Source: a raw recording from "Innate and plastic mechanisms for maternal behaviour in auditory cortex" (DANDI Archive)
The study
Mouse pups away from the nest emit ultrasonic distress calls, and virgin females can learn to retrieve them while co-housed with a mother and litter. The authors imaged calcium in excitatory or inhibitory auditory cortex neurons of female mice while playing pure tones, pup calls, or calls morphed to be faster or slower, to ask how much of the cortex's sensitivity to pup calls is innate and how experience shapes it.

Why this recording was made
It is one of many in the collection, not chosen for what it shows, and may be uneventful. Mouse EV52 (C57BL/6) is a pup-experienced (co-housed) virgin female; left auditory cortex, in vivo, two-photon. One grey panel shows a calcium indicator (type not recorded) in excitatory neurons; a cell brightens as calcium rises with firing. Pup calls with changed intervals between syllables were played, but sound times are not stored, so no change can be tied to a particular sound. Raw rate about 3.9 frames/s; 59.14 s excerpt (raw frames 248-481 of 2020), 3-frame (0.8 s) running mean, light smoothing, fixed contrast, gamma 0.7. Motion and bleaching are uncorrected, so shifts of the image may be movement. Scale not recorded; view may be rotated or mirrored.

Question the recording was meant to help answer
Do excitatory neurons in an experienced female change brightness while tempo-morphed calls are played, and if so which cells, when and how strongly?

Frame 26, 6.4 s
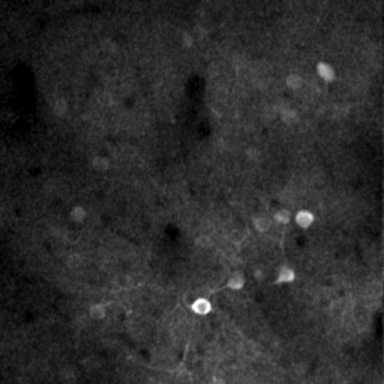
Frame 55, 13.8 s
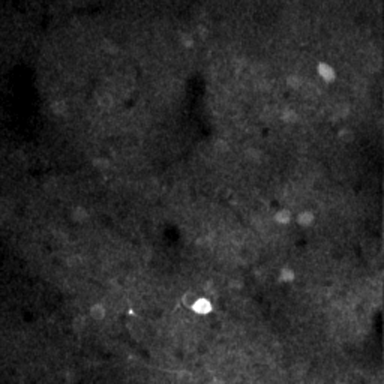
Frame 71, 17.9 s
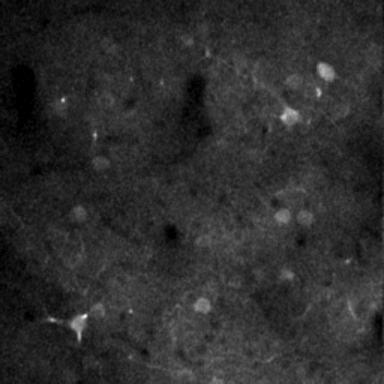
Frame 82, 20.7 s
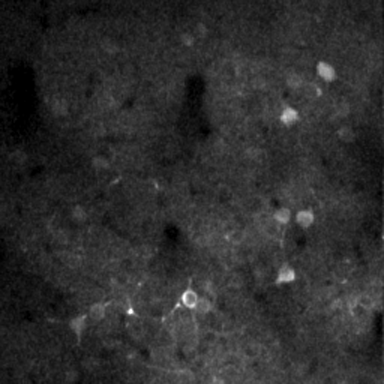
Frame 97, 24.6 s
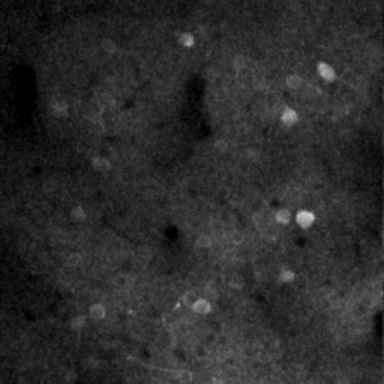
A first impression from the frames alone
The same mixed group of somata and neurites lights together at about 1.5-2 s and again at about 50.7 s. Seen: at 1.5 s the mid-left soma, the pair's right-hand cell, the bottom-edge cell and branching lower-left neurites are bright together while most other cells are dim. At 50.7 s the same three somata and neurites in the same lower-left area light together again. The mid-left and right-hand cells also coincide near 55.6 s. The mid-left cell can fire without this group (about 15.7 and 32.5 s), so the match is not simply one always-active cell. Known: auditory cortex has recurring ensembles with and without sound. Inference: this may be a re-activated ensemble or a repeat of one stimulus variant. The notes describe the two episodes separately but not their similarity. Two or three matches could be chance, because the right-hand cell fires often.

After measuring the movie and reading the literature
A few nerve cells fire together, then again
In a sound-exposed mouse auditory cortex, three nerve cells and one fine branched process brightened together twice, about 49 seconds apart, but picking the best-matching three among 21 cells would give as good a match by chance one time in five, and the group did not return as a whole in two further recordings of the same field.

Two tests went against reading this as a specific ensemble. Among 21 somata the three named cells rank 7th of 1330 possible trios, but a best trio this correlated appears in 20% of shuffled movies. Across 225 active spots, the two episodes are not significantly alike (p=0.086). Aligning the episodes to sounds, and using all 2020 raw frames, could not be done.

What is seen is real. The mid-left soma, the right cell of a pair and a bottom-edge cell brighten at about 2 s and again at 50.7 s, while the right cell's neighbour stays flat. An arched process in the lower left is the same structure both times (local correlation 0.87). The match is partial: one neurite segment lit only in the first episode, a pyramidal cell only in the second, and the right cell was already active beforehand. Contrary to the first reader, the mid-left cell was not alone at 15.7 s: the bottom-edge cell and a bead rose with it, as they did at 55.8 s, making four joint events. Outside the two episodes this triple beats chance (p=0.0005), but its members were chosen after the fact.

The group does not return as a whole in 0 of 2 other recordings of this field. In one it is absent (p=0.29, bottom-edge cell silent), in the other weak (p=0.04 once the clip start is removed) with the bottom-edge cell nearly out of view. What does generalise is a modest excess of correlated soma pairs in all three EV52 movies (9, 8 and 12 of 210, about 3 expected).

The cause is untested. Mean brightness shows a shared 40-frame phase that may mark trials (p=0.012), yet the group's onsets fall at scattered phases, which argues against a fixed-delay response. The trial length is inferred.

Processing is unlikely to have made the repeat: the 3-frame running mean blurs timing by under 1 s, so near-simultaneous and slightly sequential firing cannot be told apart, but the episodes are 190 frames apart, drift was within 0.2 px and saturation is 0.03% of pixels. The 59 s excerpt does limit the count to a few events, and overlap of processes in one optical plane may count one cell twice.

Nearest opened paper: PMC6737089 reports variable mouse A1 activity with heavy-tailed correlations and some strongly coordinated neurons. Only the setting, pup calls in an experienced female, is left as new. The source paper was not readable.

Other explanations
1) A specific three-soma ensemble, loosely re-engaged: about 20%. For: mid-left+bottom+bead coincide 4 times, leave-out p=0.0005, partial hint in 605. Against: p=0.20 after selection, one trio event with the second detector, absence in 608.
2) Repeat of one stimulus variant at a fixed delay: about 10%. For: all file lengths are 20 plus a multiple of 40 frames, suggesting 10.24 s trials (inference); mean brightness has a shared 40-frame phase, p=0.012 over five movies, peaking at 19-22 in four of five, and episode 2 starts about 5 frames after it. Against: onsets fall at phases 34, 8, 25 and 5; newly active pixels show no 40-frame locking in this movie (p=0.14). Variable delay, or different variants, cannot be excluded.
3) Arousal or movement of the animal: about 8%. Not recorded, so untestable. The episodes are not field-wide bursts (13 and 20 active spots; 27 at most elsewhere).
4) Image artefact: about 2%. See full report.
5) The lit neurite being part of a lit soma, counted twice: possible for some branches; the arch is not traceable to a soma.

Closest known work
Nearest: PMC6737089 (opened, passages), two-photon mouse A1 pyramidal cells: ongoing and evoked activity variable, pairwise correlations heavy-tailed, some neurons strongly coordinated. Same: a few strongly coactive cells in sparse activity. Differs: tones, not pup calls or co-housed females. Left as new: only the setting and these cells.
PMC8376248 (opened, passages): visual cortex ensembles tested against circular shifts, some stable, some transient. Differs: area, length, cell number.
PMC12685297 (opened, passages): different auditory cortex ensembles on repeats of the same sound. Differs: tones and holographic stimulation.
PMC4697675 (not opened, opening only): local auditory populations fall in few response states.

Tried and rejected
Bottom-edge motion artefact (r=0.04). Whole-population repeat (p=0.086). 20, 40 and 80-frame locking of newly active pixels: 15 movie-by-period tests, one below 0.05. Bright spot at (129,311) as a member: it fires on its own schedule. Peak-event pair coincidences: in 605 none below 0.05; in 608 only right cell with bead (p=0.027). A first triple-count test had too strict a threshold (6 eligible spots) and missed the known triple, so it was discarded; the corrected one finds it, 4 joint events. Stimulus alignment and full 2020-frame analysis could not be run.

